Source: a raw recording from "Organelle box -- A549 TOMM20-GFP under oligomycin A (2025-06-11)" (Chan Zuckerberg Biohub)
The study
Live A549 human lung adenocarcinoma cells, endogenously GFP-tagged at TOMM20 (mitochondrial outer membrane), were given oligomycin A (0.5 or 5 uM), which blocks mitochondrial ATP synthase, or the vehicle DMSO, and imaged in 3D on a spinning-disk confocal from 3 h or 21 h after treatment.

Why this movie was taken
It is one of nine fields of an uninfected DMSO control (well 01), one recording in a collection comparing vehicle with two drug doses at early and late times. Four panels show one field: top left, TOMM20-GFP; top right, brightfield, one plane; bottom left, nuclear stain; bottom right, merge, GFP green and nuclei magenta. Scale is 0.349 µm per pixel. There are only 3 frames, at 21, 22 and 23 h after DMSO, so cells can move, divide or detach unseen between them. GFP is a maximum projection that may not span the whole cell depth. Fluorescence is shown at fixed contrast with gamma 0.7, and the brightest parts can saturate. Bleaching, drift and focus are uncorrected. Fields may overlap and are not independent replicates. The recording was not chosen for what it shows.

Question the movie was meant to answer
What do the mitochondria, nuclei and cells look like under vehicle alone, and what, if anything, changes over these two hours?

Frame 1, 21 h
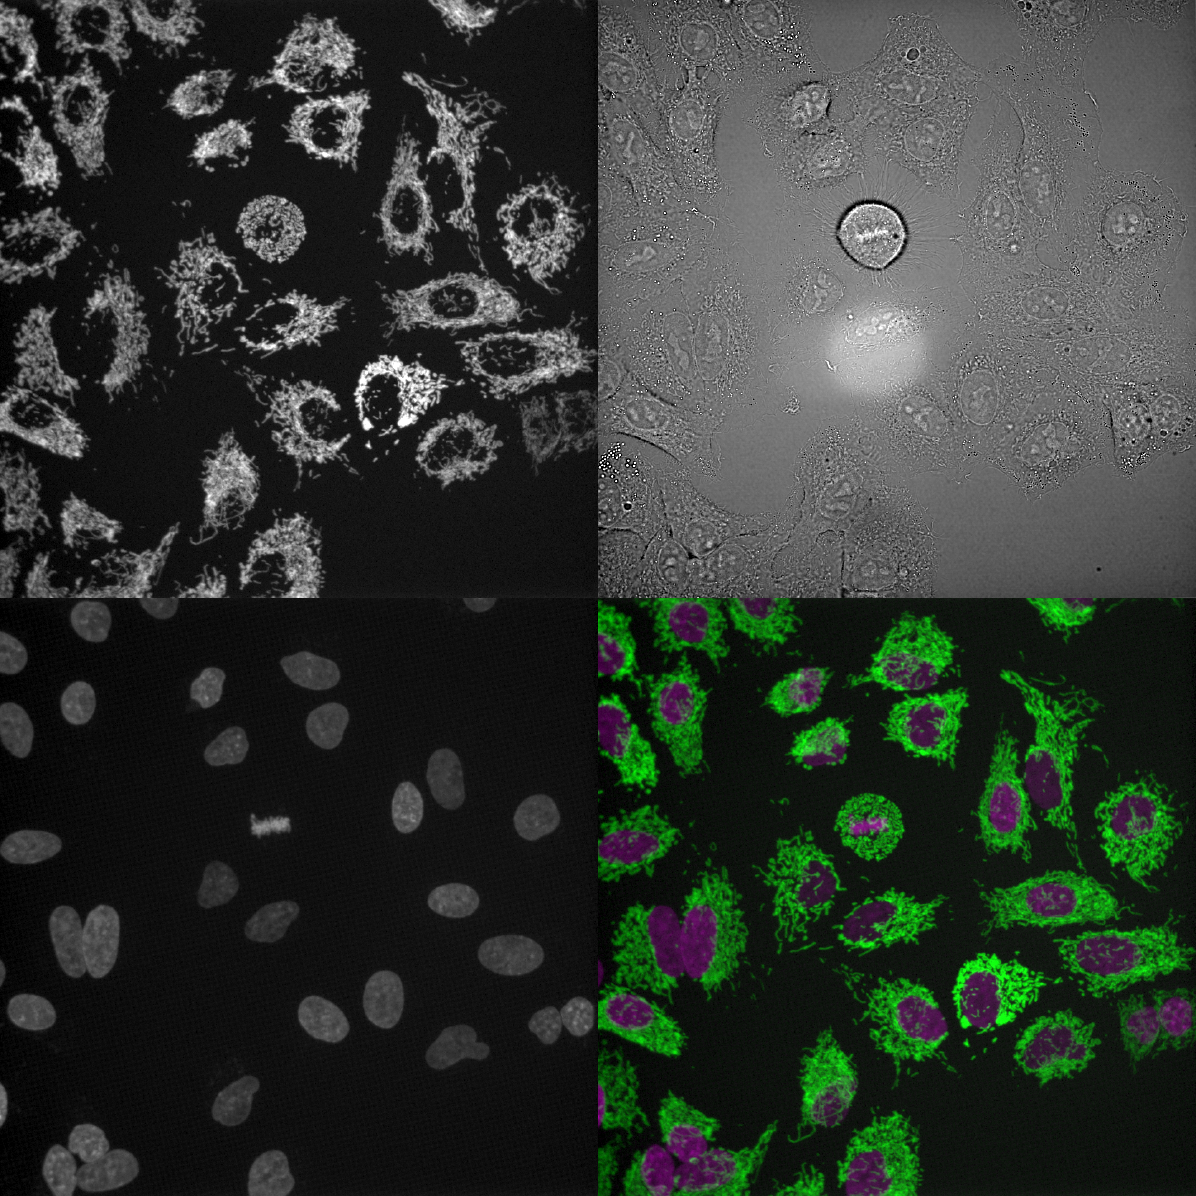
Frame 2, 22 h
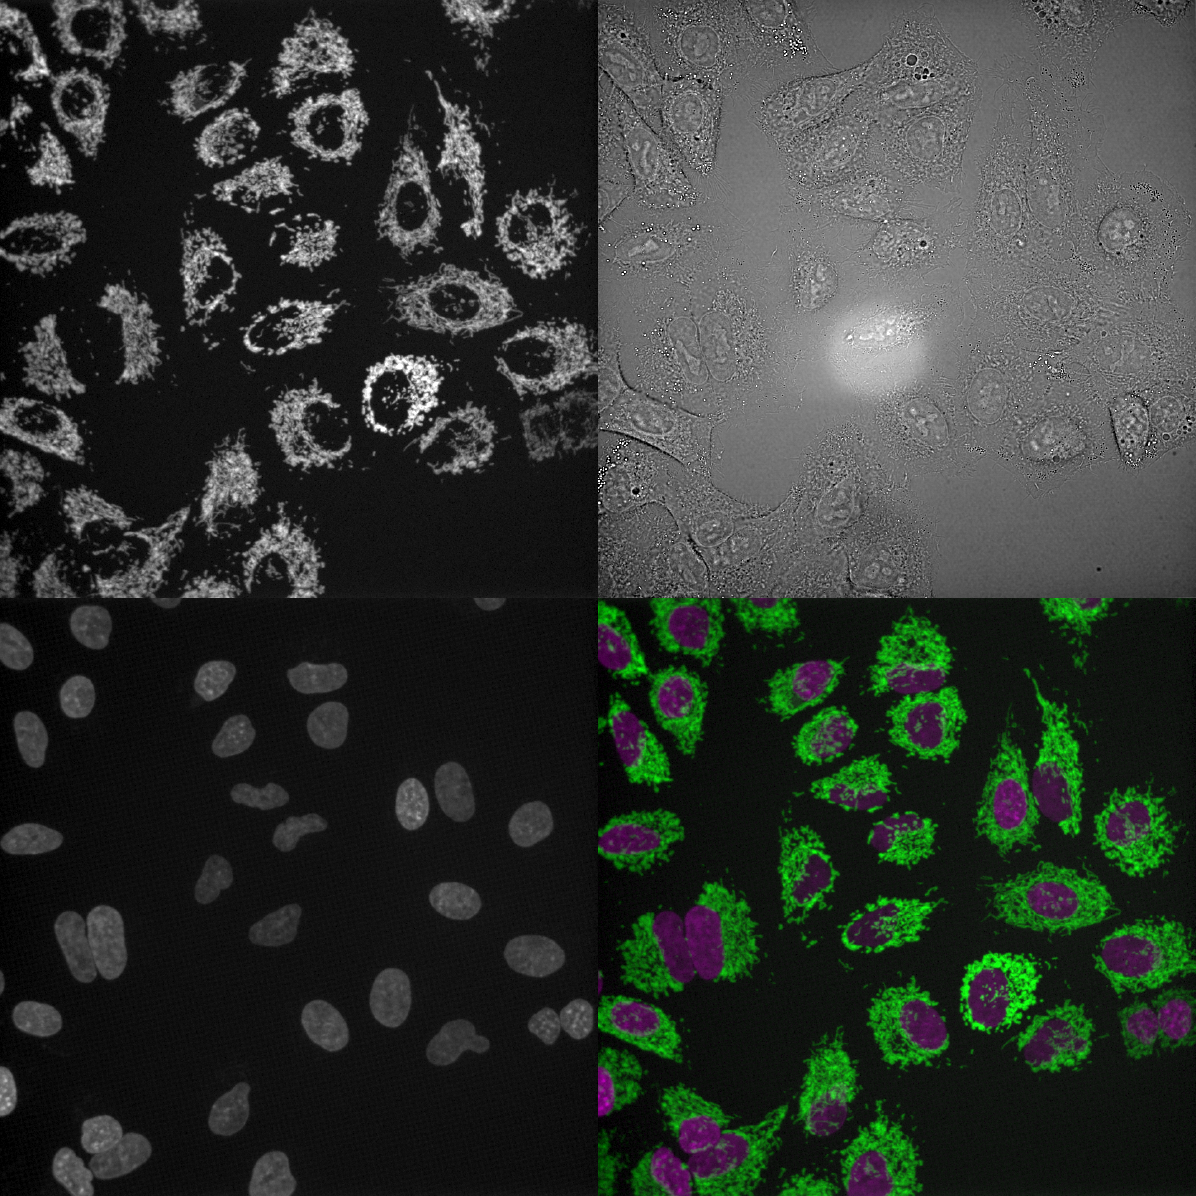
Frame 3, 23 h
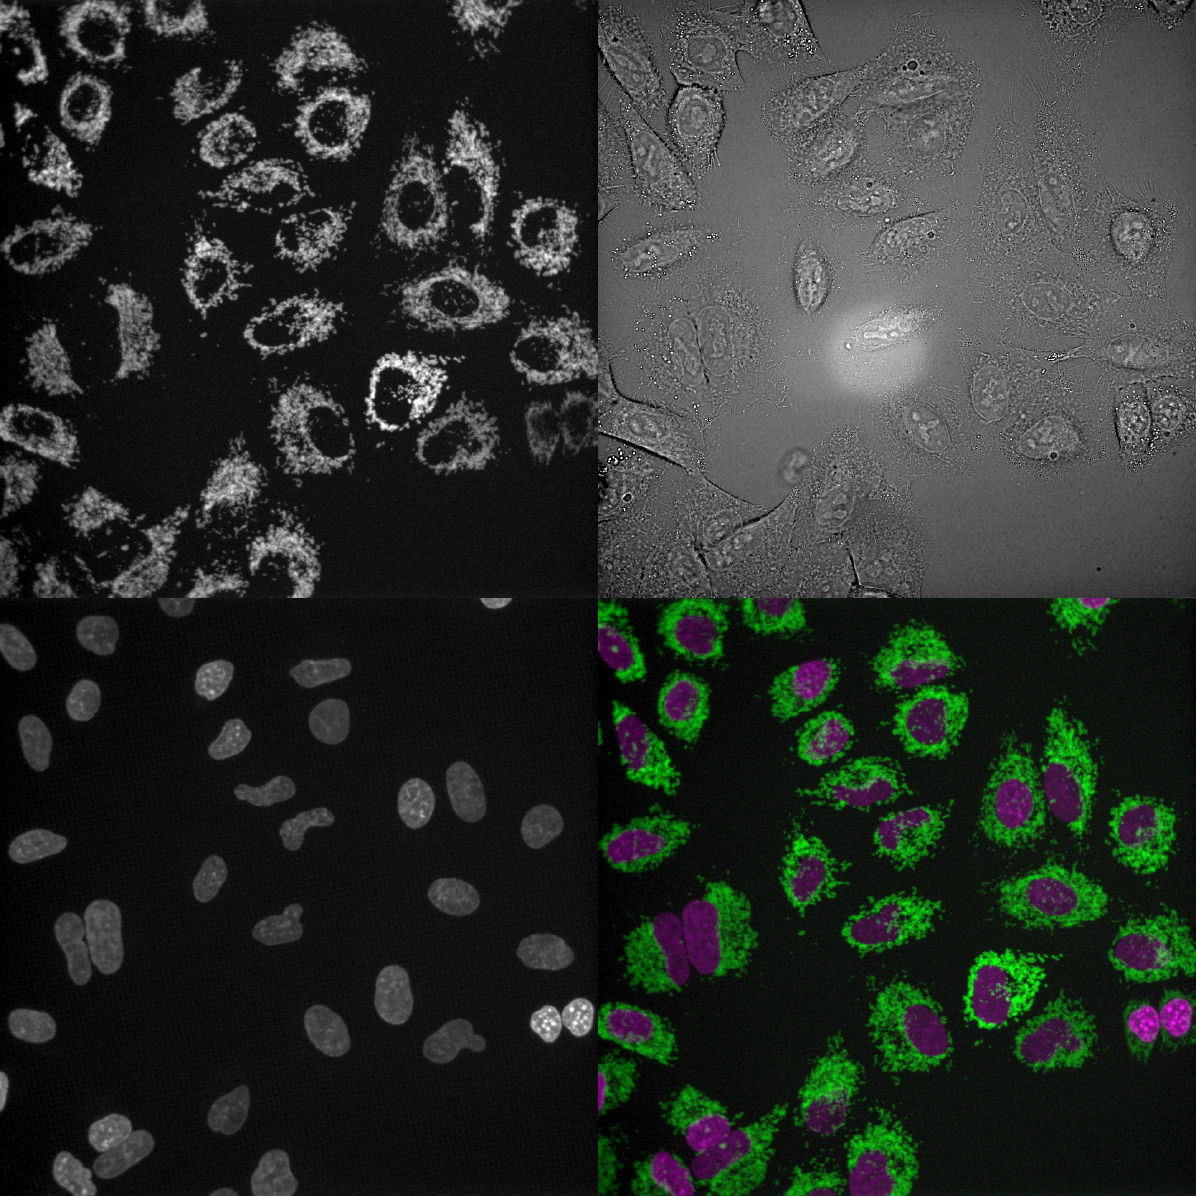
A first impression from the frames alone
Vehicle cells lose long mitochondrial tubules and draw the network toward the nucleus within two hours of recording. At 21 h TOMM20 outlines meshes with separate tubules reaching the periphery. By 22 h these tubules are shorter, and by 23 h most cells hold rods and dots nearer the nucleus. Earlier notes measured peripheral pieces falling from 2.3 to 1.9 to 1.8 µm and mitochondrial area falling by nearly a fifth, with similar change in other vehicle fields, including one first imaged 3 h after DMSO. That points to a stress tied to the recording, through light, dye plus light, temperature or CO2, more than to DMSO duration. It matters because oligomycin is expected to give the same phenotype, so the control drifts toward the drug effect. Fission outpacing fusion is inferred. Swelling, loss of outward transport or a focus shift could produce part of the look.

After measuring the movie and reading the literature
Untreated cells' mitochondria break up while being filmed
In lung cancer cells given only the solvent, the outer thread-like mitochondria became shorter in 15 of 19 tracked cells over two hours of filming, and a similar trend in other untreated fields follows the start of filming rather than time in solvent, though no unfilmed control exists to prove that filming is the cause.

No unfilmed or light-dose control exists, so what follows shows a change and its timing, not its cause.

Mitochondria in healthy A549 cells form long tubules; under stress they commonly break into rods and dots (established knowledge). In this vehicle field, long tubules reaching the cell edge at 21 h give way to short pieces by 23 h. Isolated pieces shortened in 15 of 19 tracked cells, median 2.76 to 2.07 um. Dimming and blurring the first frame to match the last does not do this: 17 of 19 cells end shorter than that control. Free tubule ends became denser in 14 of 19. A field dotted by eye scores much higher on the same measure, so it sees the phenotype. A change in projected depth cannot be excluded.

The second half of the title fails as a general claim. Distance from the nucleus fell in 9 of 19 cells and rose in 10. Some cells plainly retract. Close to the nucleus, fragmentation is weak (11 of 19). Mitochondrial area falls 13-15%, partly because GFP signal falls 19%.

Three other vehicle fields go the same way, not all significantly: pieces shorten in 60 of 86 cells pooled over four fields, and ends rise in 64 of 93. The informative comparison is between wells. Cells first viewed 21 h after DMSO resemble cells first viewed at 3 h, and are less fragmented than the latter two hours into filming (p=0.003, one well each). Time in DMSO therefore does not set the clock; the start of recording does. Rounding cells and brighter, smaller nuclei in some fields suggest wider damage.

Light is the most plausible cause, but heat, CO2 or evaporation fit equally in time. Two results go against a simple dye-plus-light account: cells with more nuclear dye did not fragment more (rho -0.09), and those whose nuclei brightened most fragmented less (rho -0.28). Fission is inferred; hourly frames cannot show it.

For the drug comparison, cells kept 21 h in 5 uM oligomycin start as tubular as vehicle and then fragment to a similar degree (1.14 against 1.12-fold, p=0.72), so extra sensitivity to filming is not supported. At 3 h the same dose is dotted from the first frame. Later frames thus mix drug and recording effects.

The record does not mention this and has no paper. The nearest opened paper shows blue light shortening mitochondria in retinal cells through Drp1; another shows lasers reshaping them, while one saw no change on repeated spinning-disk imaging. This is most likely a known imaging hazard, useful as a warning for this dataset.

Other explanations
1. Stage environment (temperature, CO2/pH, evaporation) starting with the recording: about 25%; included in the recording-linked 80%. Same timing, not separable. If the 21 h wells were already on the stage during the 3 h run, it would be disfavoured, but that is not recorded.
2. Bleaching, mild blur or projected-depth shift only: about 12%. For: GFP -19%, mild high-frequency loss, weaker change near the nucleus. Against: per-cell blur- and brightness-matched frame 1 does not shorten pieces (17 of 19 cells shorter than control; 64 of 86 pooled). Loss of a focal plane from the projection remains untested.
3. DMSO duration: about 3%. Tubular at 21 h, more fragmented at 5 h, one well each.
4. Cell rounding/retraction crowding the network: contributes in some cells; would not by itself shorten isolated pieces.
5. Swelling: ring-like pieces in oligomycin frame 3; skeleton width in vehicle barely rises (1.244 to 1.286 um), and blur could do that.
6. Dye toxicity without light, or ordinary drift of the culture: about 5%; not separable here.

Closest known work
Nearest, PMC6277708 (passages opened): blue light for 12 h shortened tubular mitochondria to dots in R28 retinal cells; Mdivi-1 or Drp1 RNAi attenuated it. Same: tubules to dots, light. Differs: LED, 12 h, other cells, mechanism tested. Left as new: only that this A549 TOMM20 dataset's vehicle fields drift similarly within two hours, cause untested.
PMC11853634 (passages opened): laser exposure, including spinning disk, produces pearl-necklace mitochondria. Same: imaging alters shape. Differs: fission-impaired fibroblasts, red dyes, beads not fragments.
PMC8161535 (passages opened): illumination swells and rounds dye-stained mitochondria; super-resolution.
PMC11083894 (passages opened): repeated spinning-disk imaging with TMRM showed no network change; a contrary case.
PMC8718804 (passages opened): GFP-range light and PC3 cells; motility, not mitochondrial shape. PMC11567556 (passages opened): imaging light changes mitochondrial and stress gene expression in enteroids.
Abstract only: PMC11468280 and PMC12738901.

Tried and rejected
Greater sensitivity of oligomycin-treated cells to filming: tested, not supported (1.14 against 1.12, p=0.72). Dye-dose account: null or opposite. Mean skeleton and long-piece fraction: blur lowers them. Length-weighted size: null in main (12 of 19 down, p=0.4) and reversed in 001000 (13 of 22 up). Whole-field radial distance: nuclear segmentation shifted, replaced by tracked cells. GFP brightness against change (rho 0.32, p=0.002): confounded by segmentation contrast. Initial ends against change (rho -0.49) is expected from regression to the mean. Brightfield footprint saturated at 1.0. Frame 3 of the oligomycin 3 h field: rounded cells, scores not interpretable.

